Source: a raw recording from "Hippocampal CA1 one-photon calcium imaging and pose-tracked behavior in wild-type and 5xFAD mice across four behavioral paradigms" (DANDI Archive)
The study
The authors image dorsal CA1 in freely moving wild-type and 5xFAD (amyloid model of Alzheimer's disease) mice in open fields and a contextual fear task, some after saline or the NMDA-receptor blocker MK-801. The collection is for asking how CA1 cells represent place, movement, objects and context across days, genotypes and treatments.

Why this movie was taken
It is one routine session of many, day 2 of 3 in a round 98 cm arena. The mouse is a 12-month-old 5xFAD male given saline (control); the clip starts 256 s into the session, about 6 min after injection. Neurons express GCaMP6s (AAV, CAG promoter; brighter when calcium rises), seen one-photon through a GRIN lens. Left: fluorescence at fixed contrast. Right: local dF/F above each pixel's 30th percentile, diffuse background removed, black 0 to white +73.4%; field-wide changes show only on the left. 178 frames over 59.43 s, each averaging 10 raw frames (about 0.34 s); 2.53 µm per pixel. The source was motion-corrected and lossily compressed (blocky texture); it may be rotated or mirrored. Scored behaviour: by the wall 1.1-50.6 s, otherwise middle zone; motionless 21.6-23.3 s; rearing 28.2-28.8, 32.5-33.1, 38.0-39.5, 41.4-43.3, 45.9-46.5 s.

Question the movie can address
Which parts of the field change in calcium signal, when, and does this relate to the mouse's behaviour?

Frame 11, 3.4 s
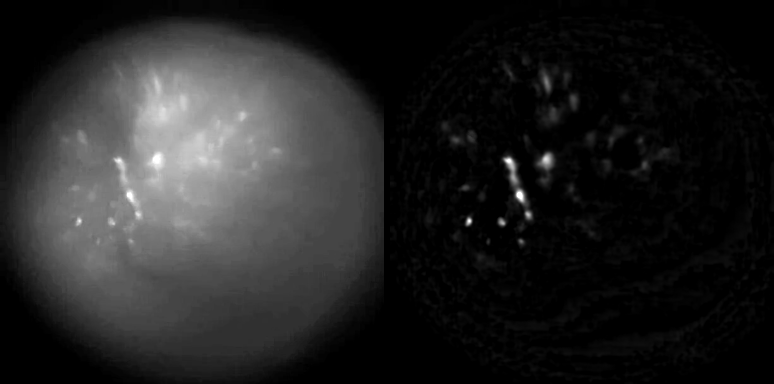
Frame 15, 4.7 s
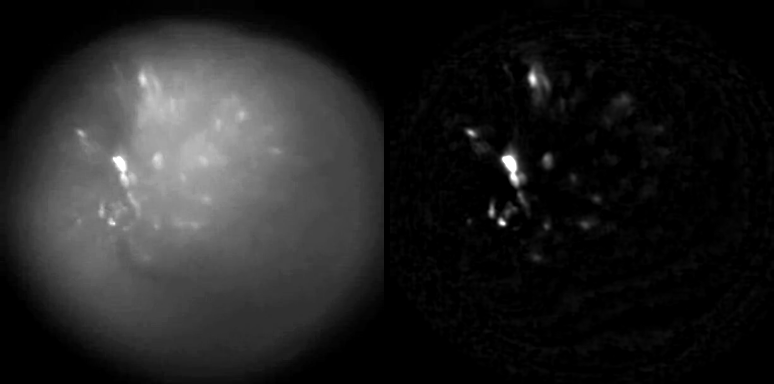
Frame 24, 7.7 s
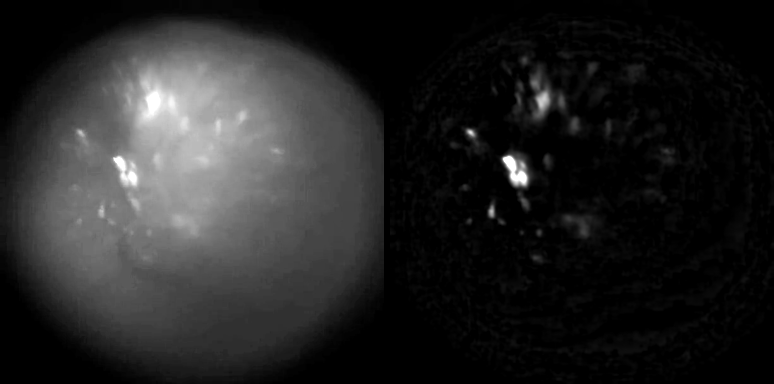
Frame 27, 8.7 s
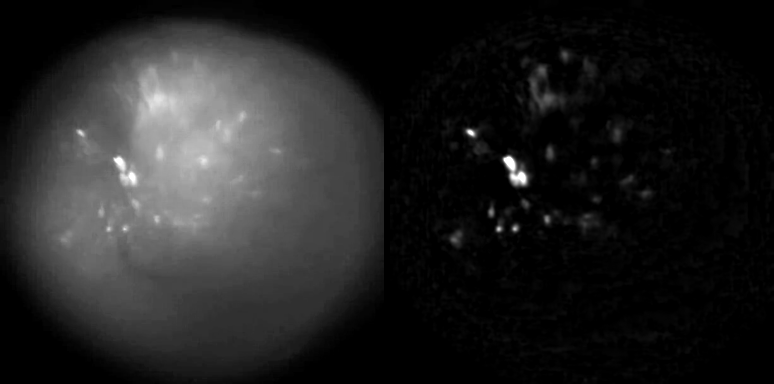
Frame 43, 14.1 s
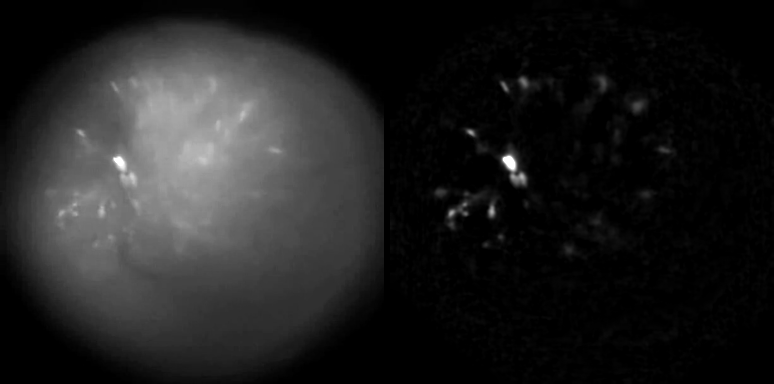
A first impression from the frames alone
The same four-source ensemble appears near 3.4 s and again near 49-51 s. Seen: at 3.4 s and at 49.0-50.7 s the active set includes the same four positions: the chain's upper cell, the source across from it, a compact cell lower on the chain, and a compact far-side cell. Three of the four remain together at 55.7 s. The source across from the upper cell is absent or very weak during other intense episodes of that cell (14-15 s and 42-44 s), so it is not light scattered from it. The notes describe each episode but do not connect them. Inference: a multi-cell pattern returning after about 46 s could mean the mouse came back to the same stretch of wall (overlapping place fields), or that an internally generated assembly was reactivated. The second episode continues after the mouse leaves the wall, so a narrow wall-place explanation may not be enough.

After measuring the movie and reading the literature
Cell group returns after about one wall lap
Four hippocampal cells that lit up together early in the minute did so again about 45 seconds later, after the mouse had walked roughly the length of one arena circuit, though whether it was back at the same place could not be checked.

Four CA1 sources that were bright together at 3-7 s were bright together again at 48-57 s. That is seen, for 4 of 4 sources, once, in one movie. In between, over 41 s, they are never all active. Their outlines match to half a pixel. They are not one cell's glare, because the upper cell saturates at 14-15 s and 42-44 s while its neighbour and the lower chain cell stay dark.

The return is wider than four sources but partial. Of 108 seeded peaks, 12 are shared between the two episodes (7.5 expected) and 17 between the stages just before them (7.2 expected); most early sources do not recur. Order is kept: the early change from one group to the next matches best at frame 136 out of 118 possible positions, r = 0.62, with no shifted data set of 500 as good. Cruder tests went against it: the lag profile and maximum similarity were inside their nulls, and two four-source episodes alone give p = 0.06.

Could processing make this? The right panel subtracts background, clips at the 30th percentile and saturates. In the left panel, without those steps, all four sources rise in both episodes and the order match holds more weakly (r = 0.35, p = 0.0002). Averaging to 0.34 s cannot create matches 45 s apart, but could hide brief order. The one-minute excerpt matters more: it holds a single return.

Why it returned is untested. The mouse was scored by the wall for nearly all of the gap and walked 260-280 cm, about one circuit of a 98 cm arena. The second episode is twice as long but covers similar ground, 32 against 27 cm. A second pass through the same place fields is therefore the plainest account, at about 70%. Yet path did not beat time (p = 0.12), and two thirds of shuffled speed records put the peak at the same distance, so the lap match is consistent with, not proof of, place coding. The second episode also outlasts the wall run. Position and heading, which would decide, are not in the clip.

The same blind test found nothing in five other movies, none known to contain a matching lap. Recurring CA1 activity around a ring is already published (PMC8775446), and global spatial coding is reported intact in young 5xFAD mice (PMC13558906). What remains new is one instance in one old 5xFAD mouse. The deposited position track would settle it.

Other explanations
Internally generated assembly, or time/distance coding not tied to place (about 15%). For: time and path lags are not separated and the pattern outlasts the wall run. Against: lap-length path and order-keeping over seconds of locomotion; nothing positively favours it.

Shared behavioural state or movement (about 8%). Rearing at 45.9-46.5 s has no scored partner at 1-2 s, and other rearing periods do not carry the pattern. Head direction is untested.

Chance overlap of slow traces chosen by eye (about 5%). For: two-episode p = 0.06; lag-profile peak p about 0.7; maximum far similarity 0.48 against a null median of 0.53; left-side sources alone block p = 0.085. Against: whole-population block p = 0.002, 0.046 without the four-source neighbourhoods; blind block p = 0.01 and blind-offset order 0 of 500.

Display, scatter, motion, refocus or splicing (under 2%). Left panel repeats it; B and C are dark while A saturates; residual motion no more than 0.6 px; no duplicate frames.

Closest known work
PMC8775446 (opened): nearest. Mice freely exploring a circular track under a CA1 miniscope (GCaMP6s among the indicators), on average 19 laps in 15 min; place cells fire on repeated entries and population activity alone rebuilds the track. Same: CA1 population states return around a ring. Differs: a track, many laps and measured position. Left as new here: only one further instance, in a 12-month 5xFAD mouse, without position.

PMC13558906 (opened in passages): 2-4 month 5xFAD mice keep global spatial encoding; uses population-vector correlation across trials. Differs: head-fixed two-photon, younger mice.

PMC12933062 (abstract only): CA1 place cells lack topography in freely moving mice; fits scattered sources.

PMC7619514 (abstract only): disrupted reactivations in App NL-G-F mice; background for the rival.

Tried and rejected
Lag-profile peak against shifts: p about 0.7. Maximum far similarity: inside the null. Source (159,189) as a fifth member: absent in episode 1, footprint r = 0.34. Peak-order Spearman: 0.39-0.68, p from 0.003 to 0.08, depending on window and threshold. Path better than time: not shown, p = 0.12. Path peak as independent evidence for a lap: withdrawn, 67% of permuted speeds give it. Mismatched stages are not wholly dissimilar in raw level (r = 0.23 and 0.26). F06 also rises to r = 0.16 near 300 cm, at the edge of its curve. Sharpness proxy falls 0.644 to 0.565 and mean brightness 116 to 103 over the clip.

